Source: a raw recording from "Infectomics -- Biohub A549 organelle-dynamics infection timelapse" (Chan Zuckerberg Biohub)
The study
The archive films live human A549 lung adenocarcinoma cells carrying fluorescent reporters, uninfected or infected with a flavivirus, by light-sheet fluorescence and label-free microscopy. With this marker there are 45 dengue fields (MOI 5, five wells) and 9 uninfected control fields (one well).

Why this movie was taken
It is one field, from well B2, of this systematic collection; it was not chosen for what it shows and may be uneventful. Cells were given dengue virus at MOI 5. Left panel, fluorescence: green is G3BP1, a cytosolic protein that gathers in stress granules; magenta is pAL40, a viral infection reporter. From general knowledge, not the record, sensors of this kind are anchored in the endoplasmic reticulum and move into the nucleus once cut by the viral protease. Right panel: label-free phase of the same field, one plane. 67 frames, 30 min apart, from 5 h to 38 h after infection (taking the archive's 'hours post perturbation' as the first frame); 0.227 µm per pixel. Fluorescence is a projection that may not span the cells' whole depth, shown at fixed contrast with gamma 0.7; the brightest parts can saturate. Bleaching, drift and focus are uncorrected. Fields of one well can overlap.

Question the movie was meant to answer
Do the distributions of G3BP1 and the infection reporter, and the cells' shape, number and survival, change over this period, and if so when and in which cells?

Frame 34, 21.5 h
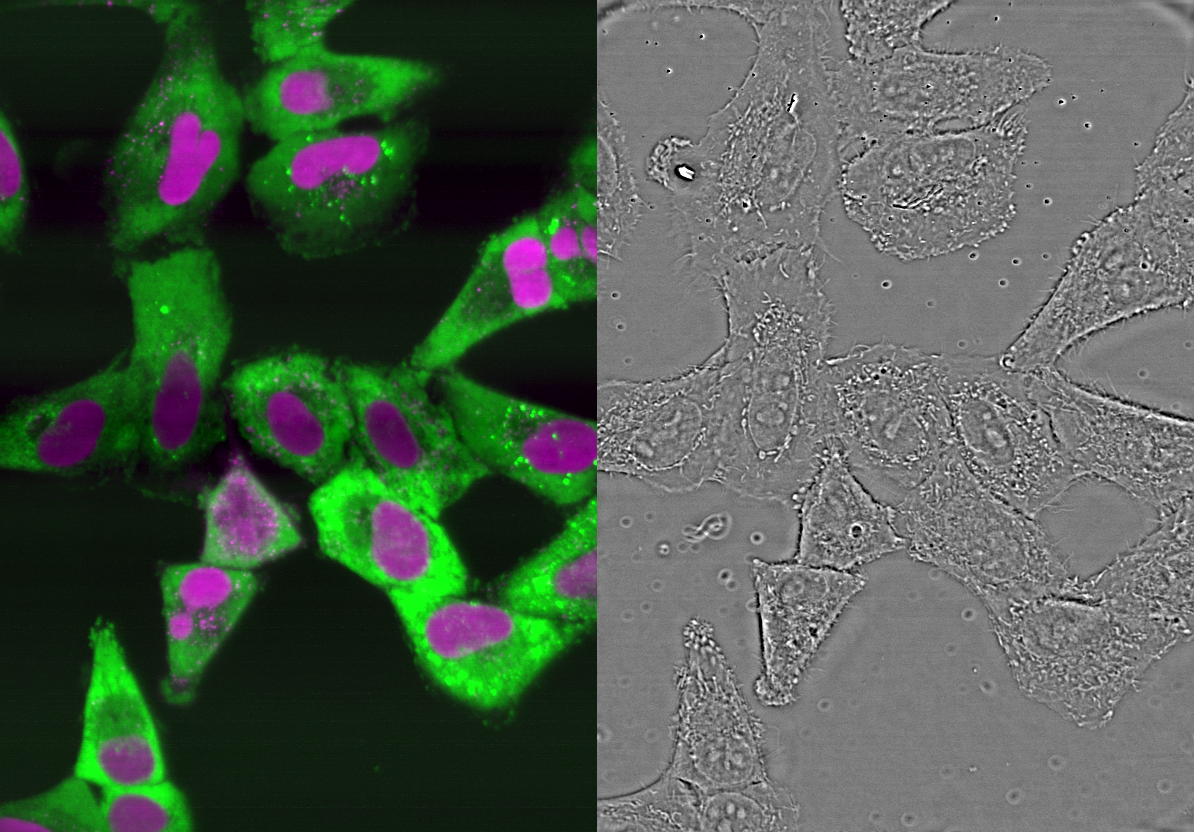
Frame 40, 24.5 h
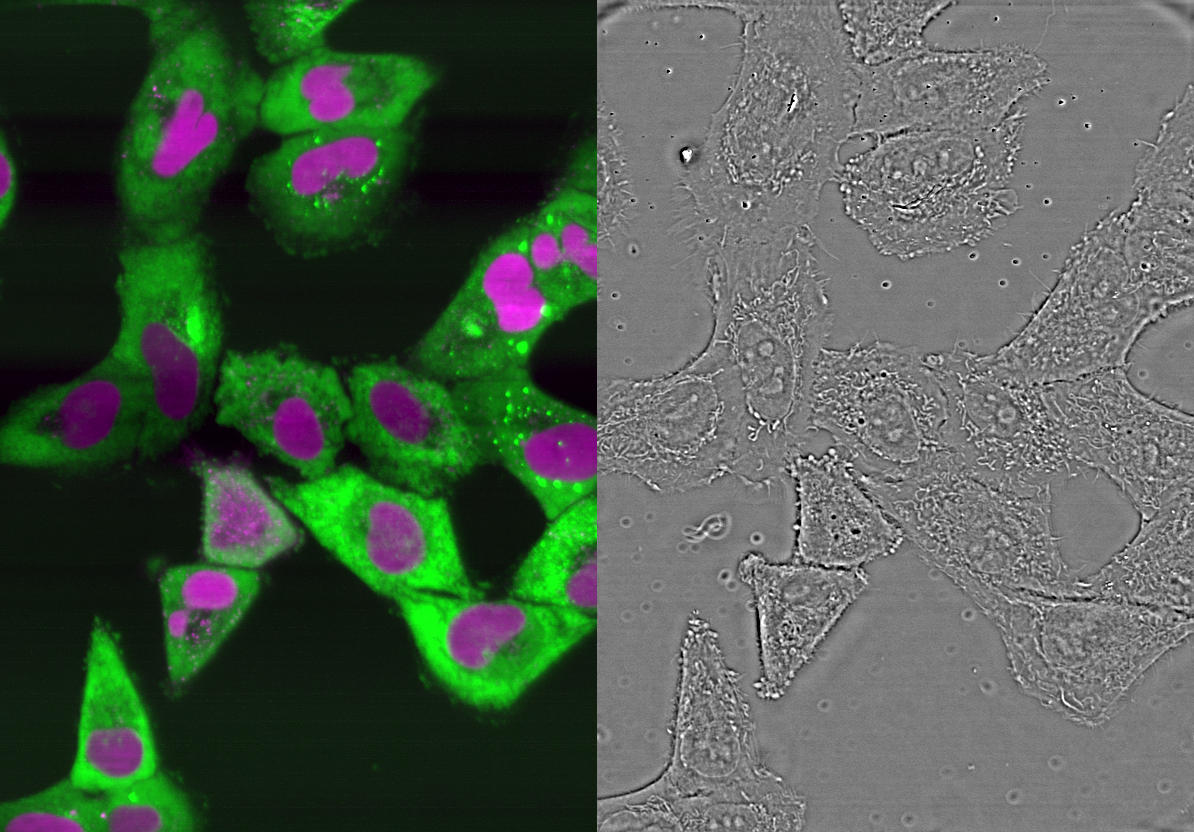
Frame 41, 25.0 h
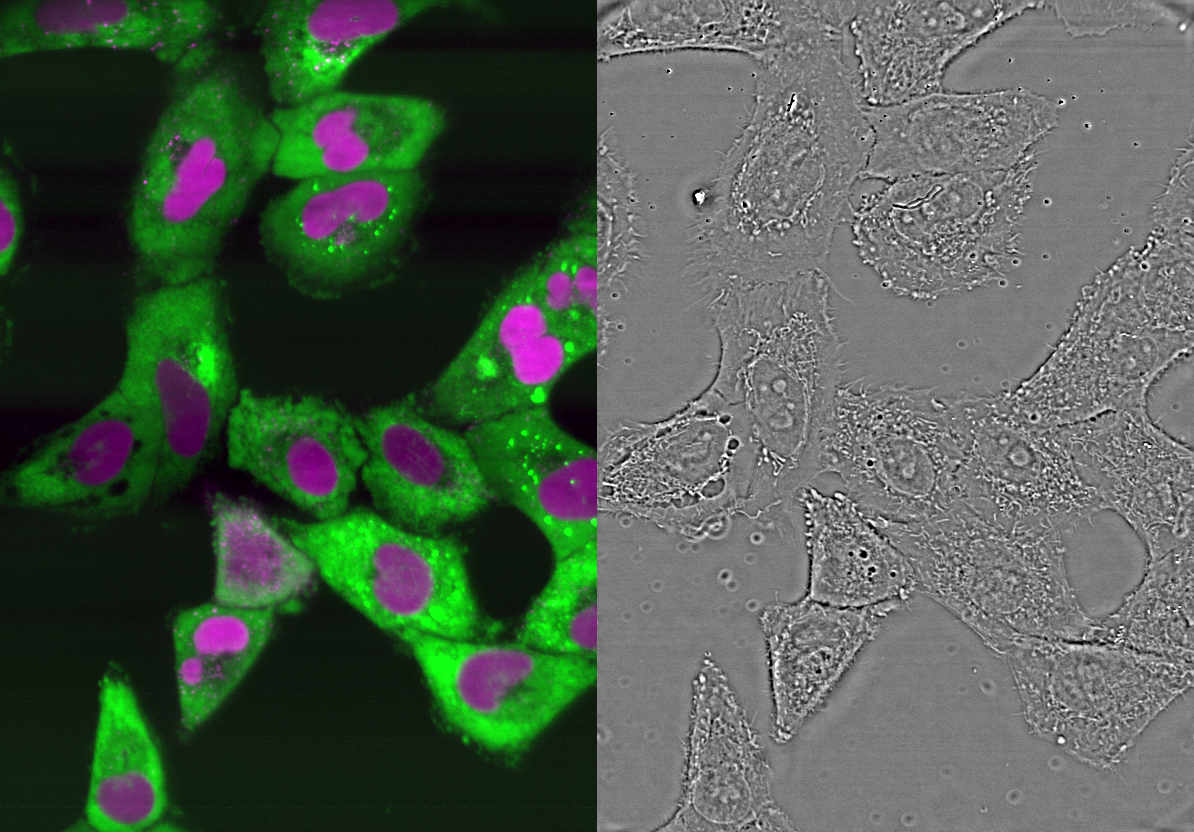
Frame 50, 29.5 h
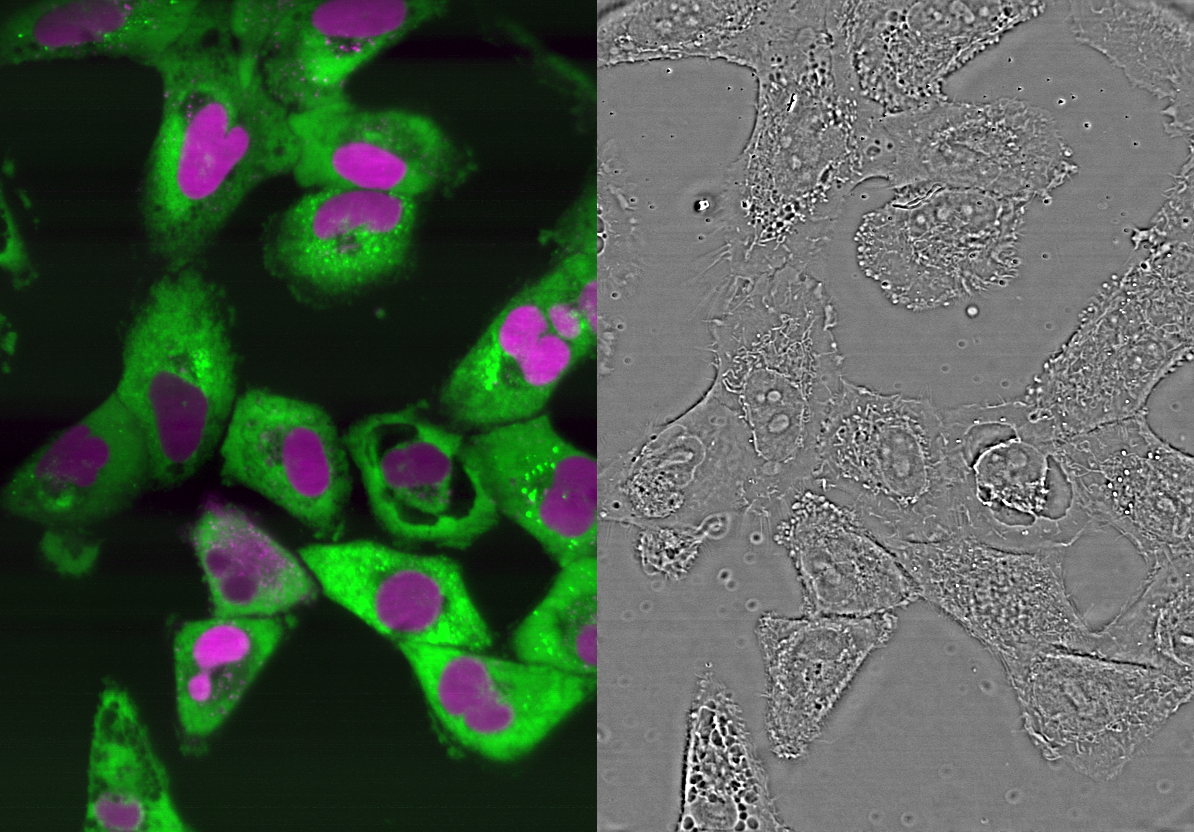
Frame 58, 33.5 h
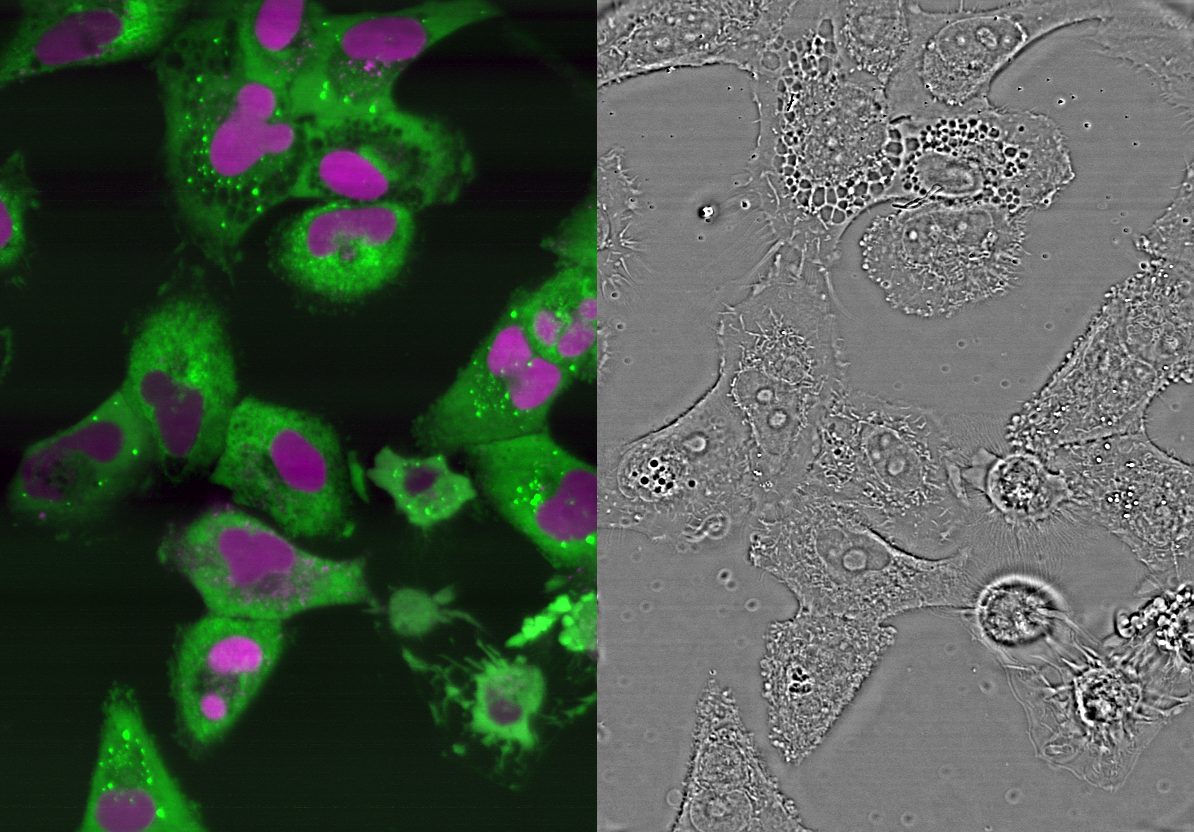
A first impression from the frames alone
Cells with sustained or recurrent G3BP1 condensates avoid obvious vacuolation and stay alive to the end. Seen: the right-edge cell keeps foci from 19 to 38 h, and the upper-centre and multilobed cells hold coarse foci or perinuclear accumulations for many hours. None shows the large vacuoles, and all are attached at 38 h. The far-left and upper-left cells, without early granules, vacuolate and die. The right central cell forms granules only about 30 min before collapsing. Counterexample: the right-edge chain neighbour had foci from 20 h, lost them, vacuolated and died at 33.5 h. Inference: sustained condensation, rather than ever having had a granule, may mark or support survival. The number of cells is very small.

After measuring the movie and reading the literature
Long-lived stress granules do not mark surviving cells
Three dengue-infected cells with lasting G3BP1 spots survived this movie, but of 25 cells with lasting spots across five wells 6 were seen to die, some full of vacuoles, so lasting spots do not reliably mark survival.

Untested first: no experiment here blocks granules, hazards were not stratified by time, and deaths were read by eye by one unblinded observer. What follows is association in 5 of 45 dengue fields.

Stress granules are often proposed to help infected cells cope, so a link between lasting G3BP1 condensates, freedom from vacuoles and survival would matter. The first reader proposed one from three cells.

Those three cells behave as described. The right-edge cell carries discrete foci almost continuously from 19 to 38 h; the upper-centre and multilobed cells carry them intermittently. None fills with large vacuoles and all are attached at the end. The upper-centre cell's later signal is more a haze than granules.

The same movie contradicts the rule: of 6 cells with at least three hours of unbroken positivity, 2 die. The upper-left cell, put in the granule-poor group, forms many bright foci in cytoplasm full of vacuoles, keeps them about four hours and collapses at 35 h. A neighbour foams, recovers, holds coarse foci and dies at 37 h. The bottom-left cell foams first, then forms lasting granules and lives. Three granule-poor cells foam and recover. One 'chain' cell seems to have entered a long mitosis.

Across five wells, 90 cells and 24 deaths, 6 of 25 cells with long runs die. An A2 multinucleate cell with a nine-hour run dies without obvious large vacuoles. Granule state at 27.5, 29.5 or 31.5 h did not predict later death: 3/11 against 21/64, 3/11 against 20/60, 2/6 against 16/64. Death was more frequent while granules were held (4.7 against 1.8 per 100 cell-hours), weakly at the strictest threshold; I do not read this as harm, because both rise late.

Results on the reader's side: in B2, B3 and B1, 0 of 7 cells positive at 27.5 h later die; all 3 deaths are in A2 and A3. Allowing for well, deaths among positive cells are slightly below expectation (3 against 4.4), within chance. Moderate protection is not excluded; it is simply not shown.

Projection, saturation and single-plane phase could misclassify faint foci or small vacuoles, but not the plain counterexamples. Foci were near absent in the one control opened. Survivor bias probably helped create the pattern (inference).

No paper accompanies the data. Nearest opened work reports protection by granules in coxsackievirus infection and granule suppression by dengue in Huh7; the passages I read do not test per-cell granule duration against dengue survival. Little new is left: a small negative result.

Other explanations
(a) Weak or context-dependent protection by early, very long granules, about 9%. For: right-edge cell (19.5 h) and a B1 binucleate cell (run of 17 frames) survive; within-well deaths slightly below expectation. Against: an A2 multinucleate cell with a run of 18 frames dies at about frame 60 without obvious large vacuoles.
(b) Granules cause or hasten death, about 9%. For: crude hazard 2.0-2.7 times higher. Against: landmark tests flat; time not controlled.
(c) Survivor bias: only living cells accumulate long granule histories. Inferred, part of the preferred explanation.
(d) Display or projection artefact. The projection may not span the cell, so foci can be missed and 'granule-free' cells misclassified; gamma and saturation hide foci in bright chain cells; light-sheet shadow bands and perinuclear haze blur the score; phase is one plane, so small vacuoles can be missed. These could shift counts, but could not produce the plain foci-plus-foam-then-collapse of the upper-left cell.

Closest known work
Nearest opened: PMC10240389 (Park and Shin 2023; passages). Arsenite-induced granules reduced coxsackievirus B3-induced death and G3BP1 knockdown increased it. Same: the protective hypothesis. Differs: virus, HeLa cells, intervention, population read-out. What remains new here is only a negative per-cell association in dengue, in few cells.
PMC5225315 (Roth 2017; passages opened): DENV in Huh7, no granules by eIF3B staining, arsenite-induced granules suppressed; cites the group's earlier 'few sporadically oscillating SGs'. Differs: cell line, marker; no per-cell link to survival in the passages read.
PMC12228806 (review 2025; passages opened): dual, bidirectional relation of granules and cell death.
Not opened: PMC13497286 (2026, virus-specific granules); PMC9562925 (persistent granules lead to death of normal cells); PMC2045667 (dengue unfolded protein response in A549).

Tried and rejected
A first spot detector was too lenient, scoring grainy granule-free cytoplasm as positive; replaced with a stricter one. A check returned nothing. Tracking first broke at the frame 40/41 jump and was corrected. Track swaps in the main movie were joined by hand. Apparent mitoses and lost tracks were censored, not counted as deaths. One death (of 24) had too little preceding signal to classify, so 23 enter the main hazard. My earlier draft said 7 of 25 long-run cells die; the list in a check gives 6. Time-stratified hazards and the other three controls were not run or opened. G3BP1-dark cells are poorly scorable.

